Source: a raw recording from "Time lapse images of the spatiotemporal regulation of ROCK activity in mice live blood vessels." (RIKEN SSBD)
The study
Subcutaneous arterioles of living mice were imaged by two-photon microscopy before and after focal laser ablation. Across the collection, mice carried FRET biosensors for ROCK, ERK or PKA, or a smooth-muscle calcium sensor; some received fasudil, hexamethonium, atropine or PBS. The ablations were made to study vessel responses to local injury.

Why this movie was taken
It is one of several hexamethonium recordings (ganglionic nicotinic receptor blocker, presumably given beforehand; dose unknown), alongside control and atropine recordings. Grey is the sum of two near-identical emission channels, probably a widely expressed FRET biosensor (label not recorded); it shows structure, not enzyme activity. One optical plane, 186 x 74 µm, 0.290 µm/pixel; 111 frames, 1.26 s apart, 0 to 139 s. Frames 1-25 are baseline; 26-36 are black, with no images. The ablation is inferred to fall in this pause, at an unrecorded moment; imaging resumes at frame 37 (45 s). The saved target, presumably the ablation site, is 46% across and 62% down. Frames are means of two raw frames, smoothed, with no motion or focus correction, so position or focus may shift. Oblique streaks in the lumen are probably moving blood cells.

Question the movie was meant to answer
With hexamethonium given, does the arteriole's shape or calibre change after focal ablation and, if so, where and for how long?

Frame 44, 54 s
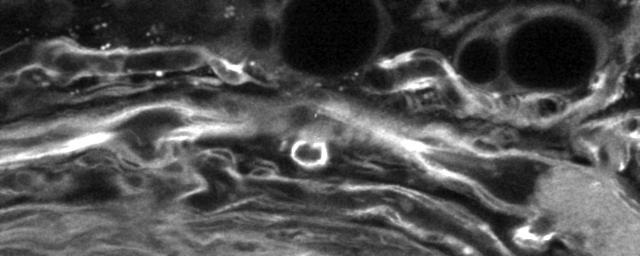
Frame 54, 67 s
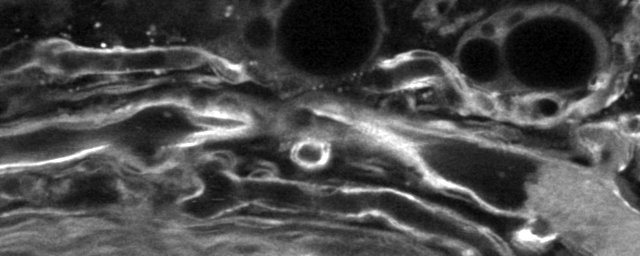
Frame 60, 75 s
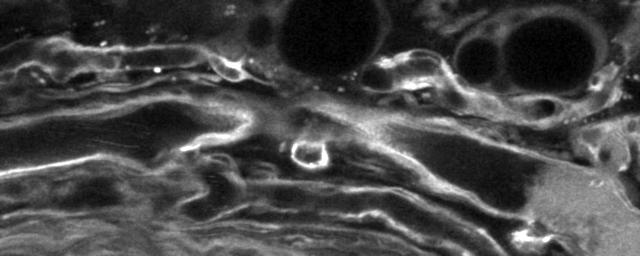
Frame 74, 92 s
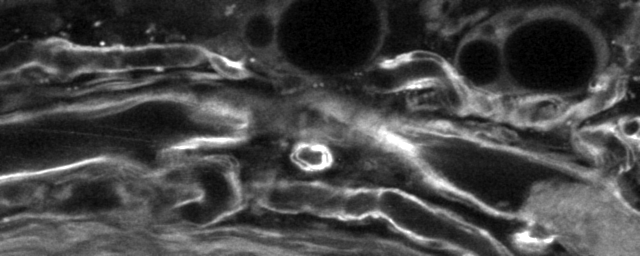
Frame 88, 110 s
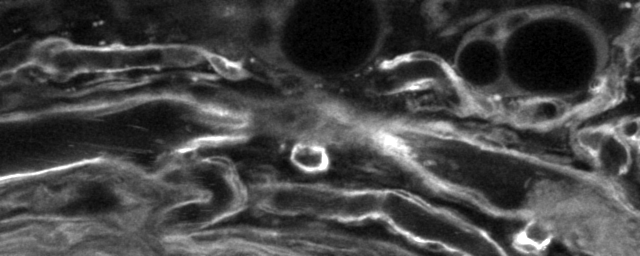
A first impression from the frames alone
The core closes a second time just after the plug vents, so lost distending pressure may drive it. Seen: between about 58 and 77 s the thrombus-side lumen tip regains length. At 76-79 s the thrombus leaves the opposite wall and long streaks cross the pocket. From about 81 to 91 s the merged wall thickens again and the tip retreats, while adipocytes hold their plane. The far segment does not re-close. Inference: while the plug sealed the pocket, trapped blood may have resisted the contracting muscle. Once a channel opened, the pocket could drain and the same active tone would close it without any new stimulus. The rival is fresh delivery of platelet thromboxane or serotonin. The notes considered low pressure in general, but not venting of a trapped volume as the trigger. One event in one vessel cannot show cause.

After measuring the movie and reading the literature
Injured artery narrows again as clot gap opens
In the one injured mouse arteriole that had an older clot beside the spasm, the stretch between them widened for about 20 seconds and then partly narrowed again from about the moment a gap opened beside the clot, but the movie cannot show that draining through the gap caused it.

What cannot be decided comes first: the tests that venting needs (pressure, muscle calcium, a 3D view of the clot, more vessels with a clot) cannot be run on these movies. The one test available, whether narrowing begins after the gap, did not support venting.

The arteriole was ablated beside an older lesion whose clot was already growing during baseline. The vessel clamped shut, leaving a pocket of lumen between the closed zone and the clot. The first reader saw the closed zone close a second time after the clot left the opposite wall, and proposed that trapped blood had escaped.

In this one event the pocket widened from about 59 s, peaked at 74-82 s and narrowed: 14.6 to 11.6 um at one position, 16.2 to 12.4 um at another; its area rose 24% and fell 19%. The tip gained and lost about 5 um. The gap opened abruptly at 77-78 s. The core itself never reopened in this plane, and part of the narrowing continued to the end.

Fits put the reversal at 74-78 s; three of four best estimates precede the gap's half-opening, with overlapping errors. The delay to 81-91 s is when the change becomes obvious by eye. The reader's refutation, narrowing before the gap, is neither met nor excluded.

A sealed pocket is hard to reconcile with the pixels. With the clot face still and touching the wall, the pocket grew by about a quarter, and earlier it had largely emptied. Fluid probably had another route. A milder version survives: the clot was a resistance and pressure fell when it detached. Rising pressure that stretched the pocket, pushed the clot aside and provoked myogenic constriction fits equally well. Platelet products remain possible.

Imaging is a partial concern. Adipocytes and the left lumen were steady, but tissue just below the pocket changed and a neighbouring vessel widened slightly, so a local tilt could contribute. Frame averaging could not.

The pattern repeated in 0 of 5 other movies. At 13 columns in four of them, reopened lumens ended at 92-100% of maximum, against 76-78% here. One of those columns, in atropine vessel 3c, dipped and recovered without a clot, and a pocket in the same vessel shrank between two contracted zones without one. None had an older clot, so the idea is untested there.

The nearest paper opened already states that arterioles with tone close when pressure falls. What is left as new is one live timing coincidence in one vessel, whose cause is unknown. No source paper was found.

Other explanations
1. Myogenic response, opposite sign (part of the 40%, about 15-20%): a refilled pocket is distended, then its muscle contracts; this is the textbook pressure-step waveform (PMC8339585). Against: the left segment re-expands and does not narrow.
2. Reverse order (also part of the 40%): rising pocket pressure pushes the plug off the wall, so gap and reversal share a cause. For: widening peaks at or just before the gap.
3. Platelet mediators or renewed contraction (about 20%). For: local to the plug side, slow, continues to the end. Against: plug present throughout, including while the pocket widened.
4. Local tilt or slow plane change (about 20%). For: tissue below changes and neighbouring widths rise; haze enters the lumen. Against: adipocytes and left lumen stable; the walls are tracked moving continuously; the neighbour is little changed (26-28 px) during the first reversal.
5. Chance coincidence of two slow processes in one vessel (about 20%): cannot be excluded with n=1.
Plug-free closing: in atropine 3c the right-hand pocket shrinks at 56-63 s between two contracted zones. It is a delayed first closure, so a partial counter-example.

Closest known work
Nearest: PMC12941644 (opened, passages), a review of critical closing pressure citing Burton 1951: arterioles with tone close when intraluminal pressure falls below the opposing wall tension. Same: pressure loss at constant tone can close an arteriole. Differs: whole-bed/clinical, no thrombus or imaged vent; here narrowing is gradual and partial. Left as new: only the live timing of a partial re-narrowing with a clot gap, in one vessel.
PMC8339585 (opened, passages): pressure step gives distension then myogenic constriction. Same waveform; differs: cannulated vessel, known pressure.
PMC11406265 (opened; none of my words matched; abstract): laser capillary injury leads to upstream constriction; no plug.
PMC8395146 (abstract only): pial microvasospasms under two-photon; no venting in the abstract.
Searches for thrombus-linked re-narrowing found no match.

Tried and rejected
- Dark-area threshold as main evidence: haze entered the lumen and thrombus brightness fell (140 to about 112). Half-level area halves the growth estimate, 48% to 24%.
- Dark-pixel counts at the gap: dominated by dark tissue outside the vessel; replaced by the wall-to-thrombus ratio, about 0.85-1.0 closed and 0.2 open.
- Small vessel ring as plane marker: box lay on mixed tissue.
- Left columns x=150, 190 failed (wall fold); x=20, 60, 100 used.
- 7e columns x=420, 560 and all of 7f failed.
- Projection or averaging: there is no projection. Two-frame means, smoothing and 1.26 s sampling blur timing by about a frame and cannot make a slow 4-um change. A single plane could, if the vessel tilted. The clip excerpt is not at issue: frames 37-111 are continuous.

